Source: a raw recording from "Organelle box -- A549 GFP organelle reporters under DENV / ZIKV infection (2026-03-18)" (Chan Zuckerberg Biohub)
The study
Live A549 human lung adenocarcinoma cells, each well carrying one GFP-tagged organelle marker, were imaged in 3D every 6 h on a spinning-disk confocal in four conditions: two uninfected replicate wells, one dengue-infected and one Zika-infected. The collection allows organelles and cell form to be compared with and without infection.

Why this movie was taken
It is one uninfected control field (well B1) of 18 for this marker; nobody chose it for what it shows. Left: GFP-tagged MAP4, marking microtubules, as a maximum projection that may not span the cells' whole depth, shown with gamma 0.7; the brightest parts can saturate. Right: label-free phase, one plane, reconstructed from brightfield. The virtual-stain nucleus and membrane channels are not shown. There are four frames, at 0, 6, 12 and 18 h after the first; in the infected wells, filming began a few hours after virus was added. Scale 0.353 µm per pixel. Bleaching, drift and focus were not corrected. Cells can move, divide or detach unseen between frames, and fields of one well may overlap.

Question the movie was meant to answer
Without virus, how do the MAP4 signal and the cells' shape, number and arrangement compare from frame to frame over 18 h?

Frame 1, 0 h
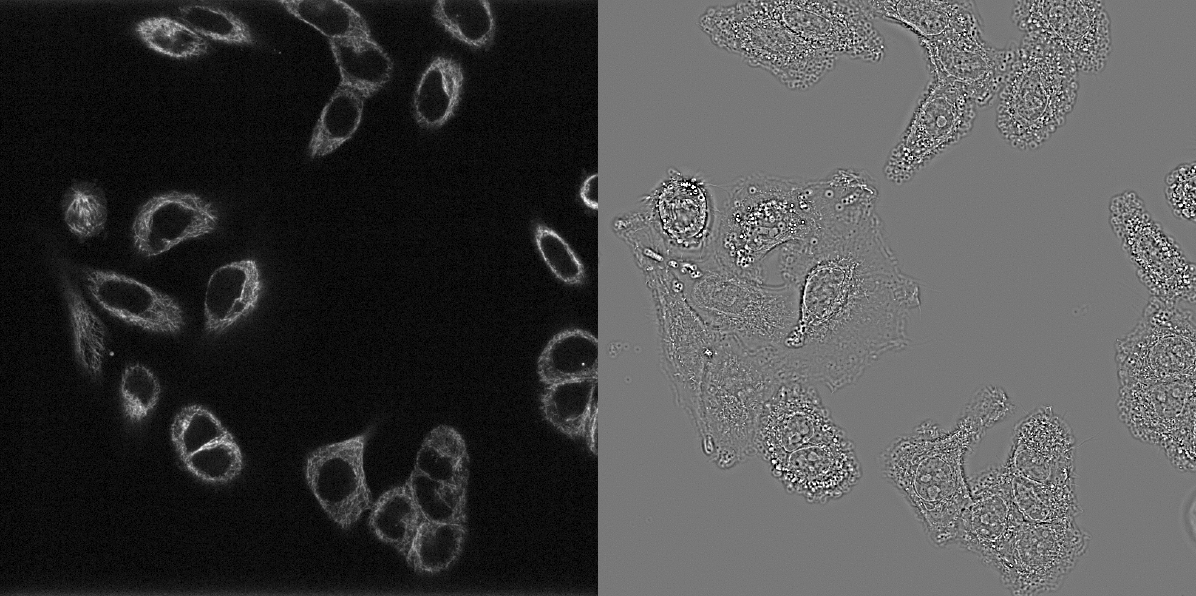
These A549 cells are epithelial tumour cells that crawl, divide and grow as loose islands, and their microtubules serve all three activities: they carry organelles and vesicles, support cell shape, and rebuild into a spindle at mitosis. MAP4 binds along the microtubule wall and stabilises it. In other cells, phosphorylation at mitosis weakens that binding, so GFP-MAP4 reports mainly the polymer it decorates. With no virus here, the field shows how much network and cell arrangement vary on their own, the baseline for judging dengue and Zika effects.

Most cells are in interphase: fine MAP4 filaments wrap around dark, MAP4-excluding nuclei, often denser on one side, where the centrosome probably lies. The cells sit in separate islands with open substrate between them. In the left island, phase shows broad, thin lamellae reaching well beyond the MAP4 signal; the projection may miss these low margins, so they need not lack microtubules. One rounded cell there has no clear nuclear void, and its thick MAP4 bundles converge toward one end. It may be in mitosis with a tilted spindle, though a rounded interphase cell caught above its nucleus could look similar. Below, two nuclei are separated by a bright MAP4-lined partition, probably closely apposed sister cells.

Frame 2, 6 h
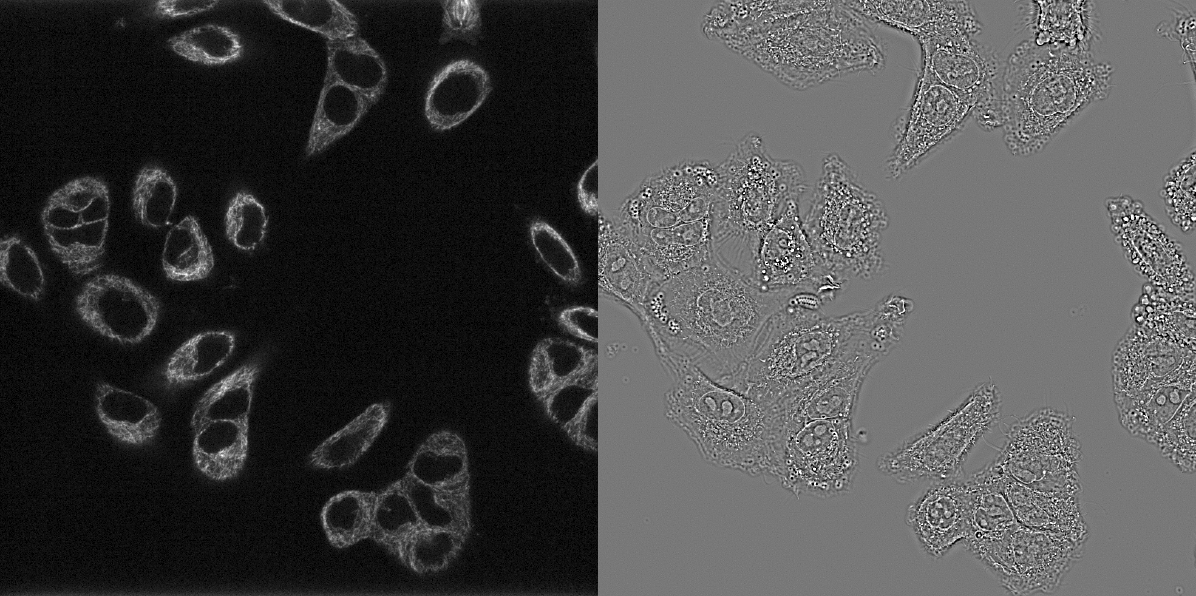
Without virus, the culture keeps dividing and rearranging while its interphase microtubule networks persist. At the rounded cell's former position now lies a flattened pair with MAP4-filled cytoplasm at opposite ends and a thin partition between. This supports the mitosis reading, with the daughters having rebuilt interphase arrays, though the division itself fell between frames. A MAP4 line also crosses the upper daughter's nuclear region, possibly marking a nuclear fold or lobe.

Two smaller neighbours nearly touch at a bright MAP4 dot, perhaps a midbody between daughters of the cell previously there. The spread cell below has given way to a slender cell and a compact one, probably another division, although migration could also explain it. At the top edge, a cell has rounded in phase around dense, aligned MAP4 bundles, probably a spindle or late-mitotic array.

The left island's broad lamella has withdrawn and a gap has opened, showing how much uninfected cells reshape through motility and division.

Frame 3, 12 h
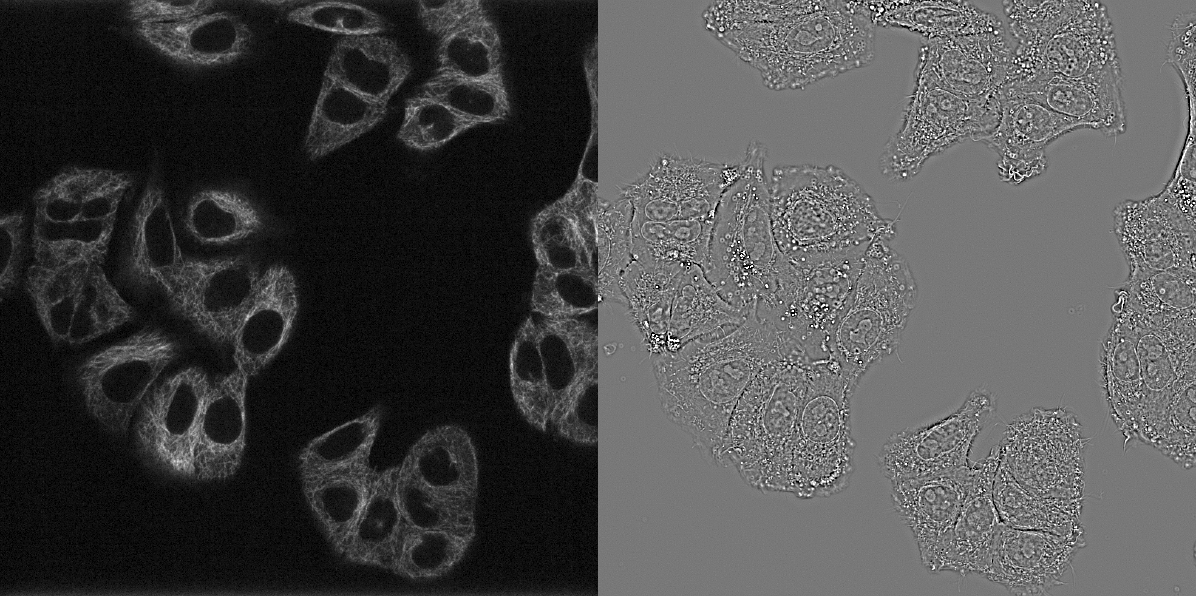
The uninfected islands are closing into more continuous sheets while their cells keep dividing; every visible cell is now in interphase. Below the earlier daughter pair, the cell with the largest measured nucleus at 6 h (about 210 µm²) has been replaced by two cells pressed together, with a MAP4 line and a phase border between their nuclei. It has therefore probably divided unseen. The left island's gap has filled as its cells spread and slid together. The slender cell near the lower island has joined it, leaving a notch; that island still has about six cells, so migration explains the change there.

Where the top-edge cell had rounded beside one spread neighbour, three interphase cells now lie, with part of another at the edge. The neighbour's nucleus had grown from about 120 to 180 µm² by 6 h, and two nuclei of 110 to 125 µm² now sit near its place, so both cells may have divided.

MAP4 now decorates a finer meshwork beyond the perinuclear rings, covering about 60% of the cell area seen in phase against 45% at 6 h. Two other uninfected fields show the same step, so it is not peculiar to these cells. Flattening or a lower projected slab could cause it, and it cannot be read as a rise in polymer.

The upper daughter's nuclear region is still split, each part with its own outline in phase, favouring two nuclei or a deep stable lobe over a passing fold. The possible midbody dot is gone, so its identity remains unsettled.

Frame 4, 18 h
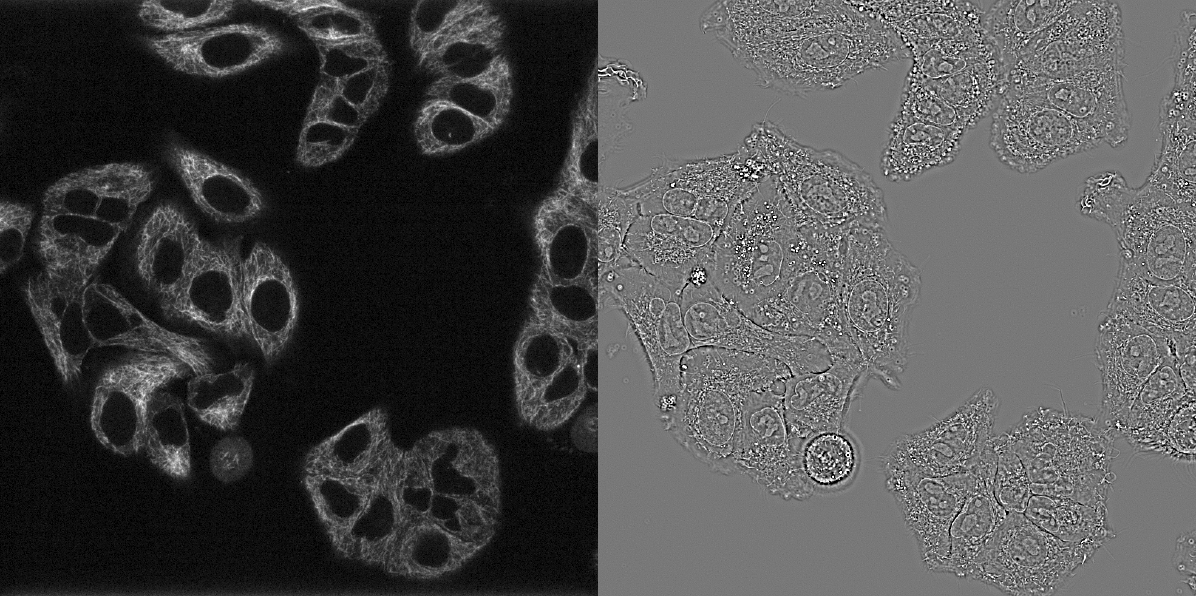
The uninfected cells are dividing actively while interphase MAP4 networks persist. In the upper-middle column, the two nuclei seen at 12 h (about 175 and 140 µm²) have been replaced by four smaller ones, each outlined in phase and partitioned by MAP4, so both cells probably divided, although not every membrane between sisters is resolved. In the lower island, one nucleus of about 120 µm² has given way to two of about 60 µm² in cells with distinct phase borders, the clearest division of this interval. The large nucleus beside them is now multilobed, so lobing occurs without virus too.

A newly rounded cell sits at the lower edge of the left island, beside three interphase cells where three lay before, so another division has probably added a cell there. It has no filament meshwork and shows mostly diffuse MAP4 with a few short central filaments. This fits mitosis, when the interphase array dismantles and MAP4 binds less tightly. In other uninfected fields, one similar dim, round cell was followed 6 h later by a nuclear pair in its place, but another blebbed and shrank, so mitosis does not guarantee survival. A second rounded cell at the right edge is also dim.

In the left island, one of the closely pressed pair has stretched between neighbours, its MAP4 bundles aligned along the extension, probably supporting a migratory protrusion. The two-compartment nuclear region above persists, so that arrangement has lasted about 12 h.

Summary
Uninfected A549 cells use their microtubules to support spreading and crawling in interphase and to build spindles at division. MAP4 reports the polymer it decorates. At 0 h most cells have filament arrays around MAP4-free nuclei, and one rounded cell holds converging bundles. By 6 h a flattened pair occupies its place, which supports mitosis followed by network rebuilding, and a cell at the top edge has rounded around dense bundles. By 12 h that cell and perhaps its neighbour have divided, a large-nucleus cell in the left island has given way to a closely pressed pair, the island's gap has closed, and the slender cell has rejoined the lower island. By 18 h four small nuclei lie where the upper-middle column had two, a lower-island cell has become two bordered cells, one cell stretches along aligned bundles, and a new rounded cell shows mostly diffuse MAP4, consistent with mitosis. Interphase arrays therefore persist through continual division and reshaping. The divisions themselves fell between frames. The wider meshwork at 12 and 18 h may partly reflect which heights the projection sampled.

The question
The movie answers this partly. Without virus, interphase cells keep filamentous MAP4 in all four frames, with no general collapse of the network. Cell shape and arrangement change clearly: broad lamellae at 0 h, a split left island at 6 h, and closer-packed sheets at 12 and 18 h. Cells cover about 41, 46, 51 and 57% of the field in phase. Cell number rises clearly: the left island, lower island and upper-middle pair together hold about 15, 19, 20 and 24 cells, although border crossings, unresolved membranes and lobed nuclei make these approximate. MAP4 covers about 41, 45, 60 and 62% of the phase-defined cell area. Two other uninfected fields, one from another well, also rise, so such a change occurs without virus, but it cannot be read as more microtubules because cell flattening and sampling height may vary. One field cannot establish a viral difference.

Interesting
1. MAP4-free regions divided by thin MAP4 lines have more than one cause. The lower-island pair at 18 h has phase borders, so it is probably recent sisters (fairly confident). In the left island, one daughter keeps two outlined nuclear compartments from 6 to 18 h, perhaps binucleate after an imperfect mitosis or deeply lobed (cause uncertain). Nuclear-envelope and membrane labels in full 3D stacks would separate these.

2. Rounded cells differ: those at 0 and 6 h hold bright bundles, while those at 18 h are dim and diffuse. MAP4 binding may change with mitotic stage, but sampling height could contribute. In other uninfected fields one dim round cell was followed by a nuclear pair and another by a shrunken remnant, so dimness does not predict outcome. Confidence in the stage is low to moderate. Minute-scale imaging with chromatin and tubulin labels would test it.

3. At 0 h the left island's lamellae extend far beyond visible MAP4. MAP4 may favour perinuclear microtubules, but the projection probably missed the thin margins, so confidence in selective binding is low. Tubulin co-staining, imaged from the substrate upward, would decide.

